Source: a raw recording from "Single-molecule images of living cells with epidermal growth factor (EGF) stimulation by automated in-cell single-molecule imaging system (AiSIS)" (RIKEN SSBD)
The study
An automated microscope finds, focuses and films living CHO-K1 (Chinese hamster ovary) cells in a 96-well plate. In the group's paper on this system, the cells were serum-starved and expressed human EGF receptor fused to GFP, and a robot added EGF (up to 60 nM) or mock solution.

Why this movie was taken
It is one well (G7, inferred from the file name) of a plate series with one short movie per well, made to collect single-molecule receptor data automatically across many wells. There is no plate map: EGF dose or mock, and time since addition, are unknown; no addition is recorded during the movie. Grey is EGFR-GFP in the basal membrane, by TIRF with 488 nm light (label and optics inferred). A spot may be one receptor, a cluster or unresolved neighbours. Single panel, 512 x 512 pixels, 0.072 µm per pixel (37 µm across); 100 consecutive frames, 33 ms apart, 0 to 3.3 s. Scaled to 8 bits (brightest spots may be clipped; brightness not comparable between movies), lightly smoothed, fixed contrast, no time binning or photobleaching correction.

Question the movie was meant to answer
How are EGFR-GFP spots distributed in the basal membrane, and how do their positions, brightness and number behave over 3.3 s?

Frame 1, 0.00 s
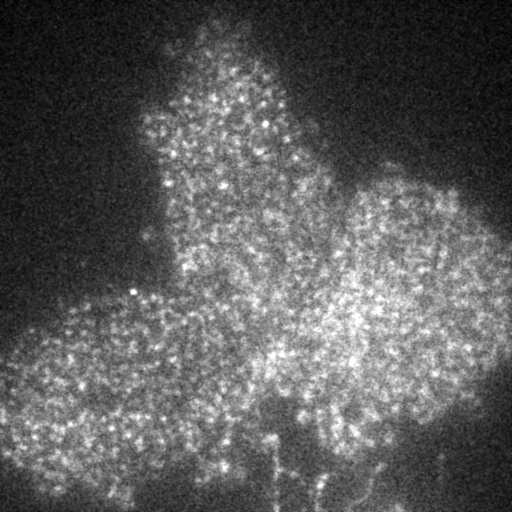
CHO-K1 cells, which make little or no EGFR of their own, here carry human EGFR-GFP in the plasma membrane pressed against the glass. EGFR is a single-pass receptor tyrosine kinase. From other work, unliganded receptors diffuse as monomers and some pre-formed dimers; EGF stabilises active dimers, whose phosphorylated tails recruit adaptors such as Grb2, and receptors then slow, cluster and enter clathrin-coated pits. The next 3.3 s can test mobility, clustering and loss of receptors, but not a full signalling response.

The receptors are already abundant across the adherent membrane of what are probably two or three touching cells. In the narrow, tapering lobe and the elongated neighbour they resolve into many separate spots of unequal brightness; the few brightest may be clusters, coated pits or unresolved neighbours. In the broad, rounded cell and where the lobes meet, spots merge into a dense mottle, through higher receptor density, closer contact or overlapping membranes, so single receptors cannot be counted there. Thin, beaded strands beyond the cell margins also carry EGFR, so they are membrane-bound, probably retraction fibres or filopodia. One frame cannot show whether receptors are moving, and the punctate pattern alone does not reveal whether EGF is bound.

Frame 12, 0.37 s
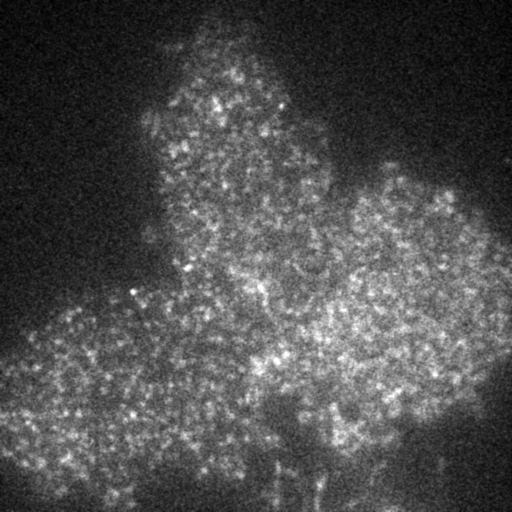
The receptors are mixing laterally within a membrane that otherwise holds still. Over 0.37 s the EGFR-GFP spots in the tapering lobe and elongated cell reshuffle almost completely, with only about one in seven still matched beyond chance, while the cell margins barely move, so whole-cell movement is not the cause. Free EGFR in other cells (about 0.1–0.4 µm²/s; PMC6650801) would travel roughly half a micrometre in this time, about the spacing between spots, so individual identities are easily lost. The bright spot on the elongated cell's edge near the notch between these two lobes stays put, probably an immobile cluster, a coated pit or receptor stuck to the glass.

The EGFR signal also falls by 14–18% in every lobe and in the strands. GFP bleaching is the likely cause; endocytosis is too slow, and the stable outline argues against detachment. Against that fall, a small patch where the lobes meet brightens by about a tenth between 0.17 and 0.33 s and stands out as a short ridge. Receptors have probably gathered there, or a fold has settled closer to the glass; dimming surroundings alone would not raise its signal. Mobility alone does not reveal whether EGF is bound.

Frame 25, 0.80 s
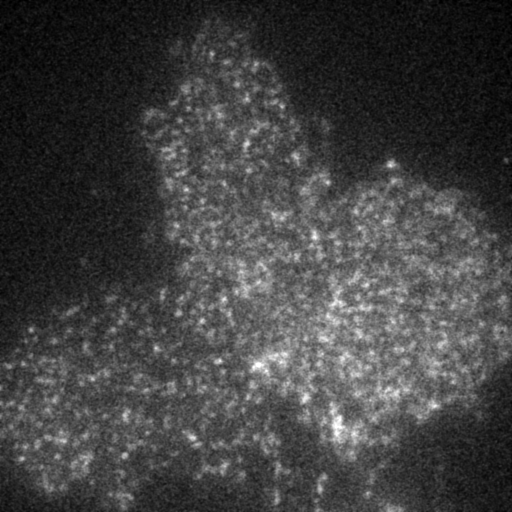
The receptors keep exchanging positions, but now they do so around a few stable membrane sites. Most EGFR-GFP spots in the tapering lobe and elongated cell again cannot be matched across 0.43 s, whereas the bright patches near the junction and at the lower edge of the broad cell stay put as their fine texture changes. That lower edge loses only about 3% of its signal while the broad cell's interior loses 17%. Mobile receptors probably replenish places where membrane is folded, overlapping or closer to the glass, or where they are briefly held; the movie cannot separate these. A spot on the broad cell's upper margin also brightens, peaking at 0.80 s, so receptors can accumulate at an edge within half a second.

The compact, stationary spot on the elongated cell's edge near the notch persists to 0.73 s and is gone one frame later, without moving away. Such abrupt loss suggests one or a few GFPs bleaching or blinking off, and argues against gradual bleaching of a large cluster; its brightness was clipped, so earlier partial steps could be hidden. Detachment is also possible.

The overall receptor signal keeps falling within unchanged outlines, consistent with continued bleaching rather than receptor removal.

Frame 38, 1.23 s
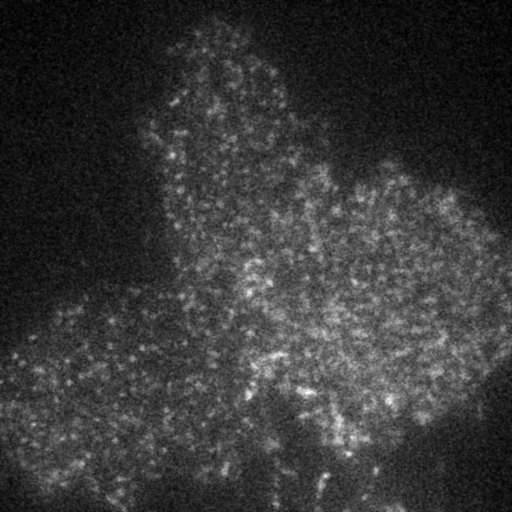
The receptors continue to turn over around fixed membrane sites. The EGFR-GFP signal drops further across all lobes while the outlines hold, and the mottled patch where the lobes meet now resolves into a small group of separate spots. The patch has kept its place since before 0.40 s and dims only a little more slowly than the membrane around it, so it is more likely a lasting site with fewer fluorescent receptors than a new assembly.

The ridge nearby, beside the gap, keeps its place, but its brightest end fades from about 1.10 s while a bead just beyond it, toward the elongated cell, persists. Receptors therefore probably exchange, bleach or redistribute along a stable fold or cell edge. A spot on the broad cell's lower margin stays in place from about 1.03 s and is bright and elongated at 1.23 s. Receptors have been held or replaced there for at least 0.2 s, longer than a free receptor would stay; clustering remains unproven.

The spot on the broad cell's upper margin dims over several frames, unlike the abrupt loss at the notch. Because it had first brightened, receptors gathering and then dispersing, or a brief change in membrane height, fits better than bleaching alone.

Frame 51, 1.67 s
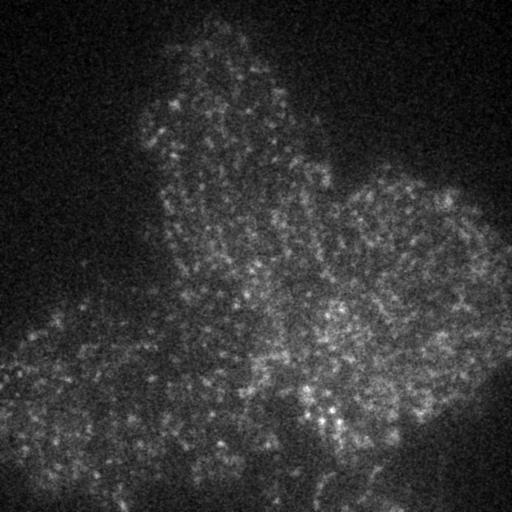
EGFR is now regrouping into discrete sites along the broad cell's lower margin, next to the gap facing the elongated cell. Beside a streaky band there at 1.30 s, two compact spots stand out by 1.47 s, one of them new since about 1.37 s, and by 1.60 s the band itself has condensed, leaving about five spots, most still in place at 1.67 s. The margin as a whole gains no signal: it falls about 7% while the broad cell's interior falls 12%. Receptors are therefore mostly redistributing within an enriched edge, pausing in confined patches, with some resupply from nearby membrane; small folds settling closer to the glass or GFP blinking could contribute. In other cells EGFR stays immobile for about a second at a time (PMC4648588), long enough for these spots. Coated pits usually take 30–60 s to build (PMC2731173), so receptors filling existing sites is likelier, and EGF need not be involved.

At the junction, the separate spots blur into a diffuse patch by about 1.37 s and only partly reappear, so receptors also redistribute within that patch. The nearby ridge persists, again suggesting a stable membrane feature with changing occupancy.

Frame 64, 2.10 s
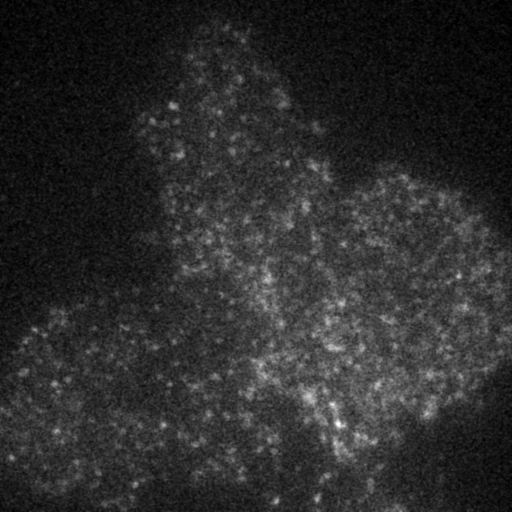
The EGFR spots on the broad cell's lower margin turn over individually while the sites they occupy persist. One disappears between 1.67 and 1.73 s and others weaken by about a quarter to two-fifths, but spots return at or close to two points about 1.1 µm apart, and by 2.10 s both lie along a bright streak. Free receptors could cross about 0.2 µm in 66 ms, so brief encounters or overlap along a folded edge would explain the flicker, with GFP blinking or small changes in membrane height also possible; the return to the same points suggests that something fixed in the membrane or beneath it holds receptors or lets new ones in. Such fluctuation argues against rigid EGF-induced clusters, but not against receptors exchanging through an existing coated pit.

The bent ridge at the junction behaves similarly: its lower end brightens around 1.80–1.87 s, then becomes diffuse, while the ridge itself remains. This again suggests changing receptor occupancy on a lasting membrane feature.

In the strands beneath the broad cell, the more continuous EGFR signal breaks into sparse beads, as it already had by 1.23 s. One bead appears to shift about 0.4 µm along its strand by 1.83 s, so receptors probably move along these membrane tubes, while bleaching thins their number. The cell outlines still hold.

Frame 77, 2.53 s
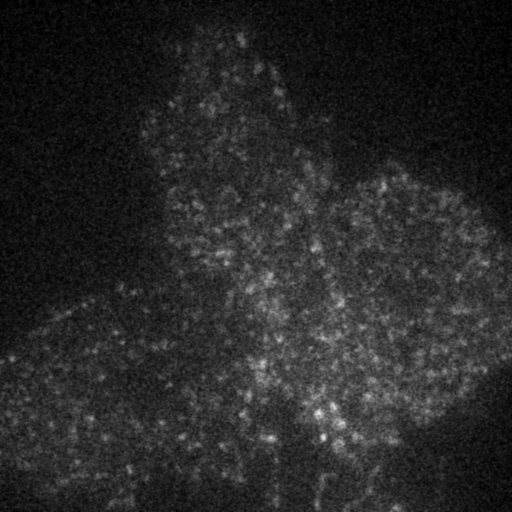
EGFR is outlining stable membrane edges, each marked by a changing set of receptors. A thin line through the junction between the tapering lobe and the broad cell is continuous at 2.17–2.23 s, almost lost at 2.33 s, partly back by 2.47 s and beaded at 2.53 s. It keeps the course it showed in fragments at 1.50–1.80 s, so it is probably a cell–cell border, overlapping edge or fold, where membrane out of the focal plane or doubled adds receptors. The elongated cell's outer margin, already beaded by 1.50 s, draws into a nearly continuous thin line at 2.40–2.53 s. A faint arc also follows the gap from the ridge toward the broad cell's lower margin, clearest near 2.20 s and weaker by 2.50 s.

On that lower margin, compact spots are present throughout and form a group of about five at 2.53 s. Individual spots turn over, but the site recurs, favouring a lasting membrane feature over stable receptor clusters.

The strands below look more continuous again. Bleaching cannot restore signal, so receptors moving along the strands, or small height changes, must contribute to their beading.

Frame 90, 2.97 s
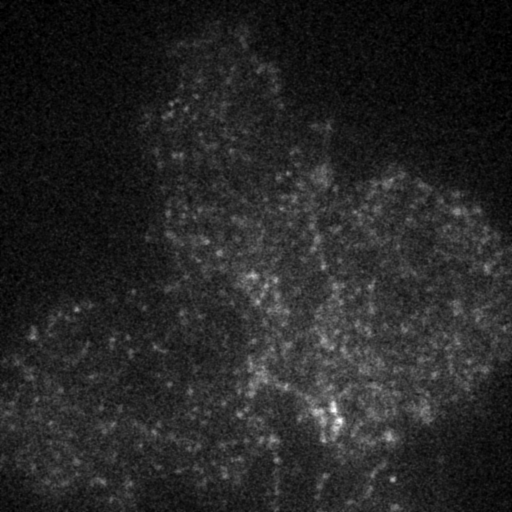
EGFR is held or repeatedly replenished at fixed points on the broad cell's lower margin. Two spots about 1.1 µm apart keep their places throughout these 0.44 s while their brightness varies, and both are bright and elongated at 2.97 s. They are about as bright as the same points were at the start, although the broad cell's membrane has lost about 60% of its signal. Freely diffusing receptors would leave within a few frames, and a closed cluster should bleach like its surroundings, so unbleached receptors probably keep joining these points; membrane moving closer to the glass could add to the effect. Small folds, adhesion-linked patches, exchanging clusters or coated pits remain possible. In other cells EGFR gathers, immobile, in coated pits even without ligand (PMC4648588), so stable positions alone do not indicate bound EGF.

From about 2.70 s, EGFR again traces the thin arc from the ridge to this site, still distinct at 2.97 s. It borders the gap facing the elongated cell, so it is probably the broad cell's edge, occupied intermittently.

Elsewhere, receptors keep reshuffling and their signal falls within steady outlines. The beaded border above also persists, consistent with a lasting membrane edge.

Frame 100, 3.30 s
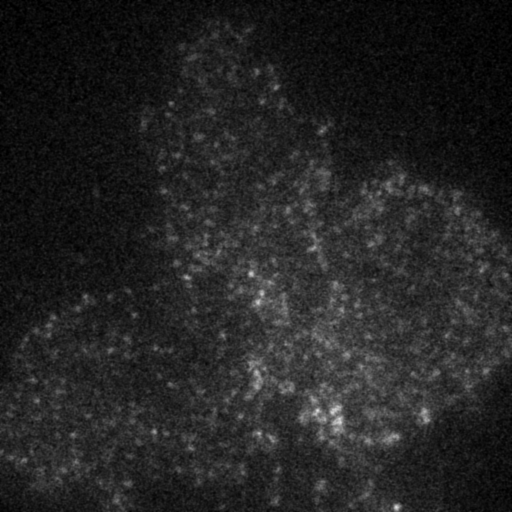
EGFR ends the movie as it began: mobile across most of the membrane, but repeatedly enriched at a few fixed sites. The broad cell's lower-margin patch keeps its place, and its two lasting points stay occupied, while the elongated spots give way to a broader group of compact ones by 3.13 s. This suits receptors exchanging within a lasting fold, adhesion-linked patch or trapping site better than one rigid cluster.

The arc leading to it has largely broken up by 3.07 s, leaving a bead or two, so changing receptor occupancy or membrane height governs when this edge is visible. In the junction patch, one compact spot holds its position from 2.97 to 3.30 s, peaking at 3.20 s, and a second brightens from 3.23 s, suggesting brief confinement. An isolated spot below the broad cell, off the strands, appears at 2.93 s, stays still and vanishes after 3.10 s. Such a brief on–off visit suits one or a few GFPs blinking, or a fluorescent fragment touching the glass and then bleaching or leaving, rather than receptor in the cell's membrane.

Outlines stay steady, so bleaching probably drove most of the signal loss across the movie, about 70% in the tapering, elongated and broad lobes but only 43% on the lower margin. Nothing here establishes whether EGF was bound.

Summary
EGFR-GFP moves laterally through the basal membrane of adherent CHO-K1 cells, probably two or three touching each other. At 0 s receptors are abundant, forming separate spots in the tapering lobe and elongated cell and a dense mottle in the broad cell. By 0.37 s only about one spot in seven can still be matched beyond chance, although the outlines hold, so receptors are mixing within a nearly still membrane.

Against this turnover, a few sites keep their place: the junction patch and the ridge nearby, a border through the junction and, above all, the broad cell's lower margin. That margin is enriched throughout: its receptors form a streak, regroup into about five compact spots at 1.60–1.67 s, fluctuate, and form groups of spots again at 2.53–3.30 s. Two points there, about 1.1 µm apart, are occupied in nearly every frame and end as bright as they began, while the broad cell's interior falls to about 37%. Mobile receptors probably keep replenishing a fold, adhesion-linked patch or trapping site.

The receptor signal falls by about 70% across the lobes, most likely by GFP bleaching, since endocytosis is too slow and the cells do not visibly retract.

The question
The movie answers this partly. Receptors are spread across the whole adherent membrane, with extra signal at the junction, lower margin and strands. Most spots change position within 0.37–0.43 s; a few sites persist while their brightness fluctuates (0.00–3.30 s). Two small stationary spots vanish abruptly, one after 0.73 s and one after 3.10 s, as expected for one or a few GFPs bleaching or blinking; the second had appeared only at 2.93 s, off the cell, and may not be membrane receptor.

Detectable spots fall by about 40% in the tapering lobe and elongated cell (from 1.4 to 0.8–0.9 per µm²) and dim by about half. Crowding hides the count in the broad cell, and bleaching hides the true receptor number everywhere. Diffusion coefficients and cluster sizes need frame-by-frame tracking and intensity calibration. EGF binding cannot be judged.

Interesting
1. Receptors at cell rims outlast those inside: the outer micrometre keeps about 45–65% of its signal, membrane more than 4 µm inside about 31–35%, and the gradient follows the upper margins of all three lobes. Unbleached receptors may diffuse in from the upper membrane, roughly 1–2 µm in 3 s at typical mobility. Confident of the pattern, moderately sure of the cause; weaker illumination of curved edges or stray light could contribute. Test: flat-field correction, then bleach the basal membrane and follow recovery inward from the edge.

2. Two points on the broad cell's lower margin hold their brightness while everything around them bleaches. They could be folds, adhesions or endocytic sites fed by mobile receptors. Confident that they persist, unsure what they are. Test: co-image a membrane dye, paxillin and clathrin, with and without EGF.

3. EGFR on the thin strands alternates between continuous and beaded (1.23, 1.67, 2.10 and 2.53 s), and some beads appear to shift about half a micrometre along their strand. Receptors may move along membrane tubes, or the tubes may change height. Low to moderate confidence. Test: sparse receptor labelling with actin and membrane markers, tracking in three dimensions.

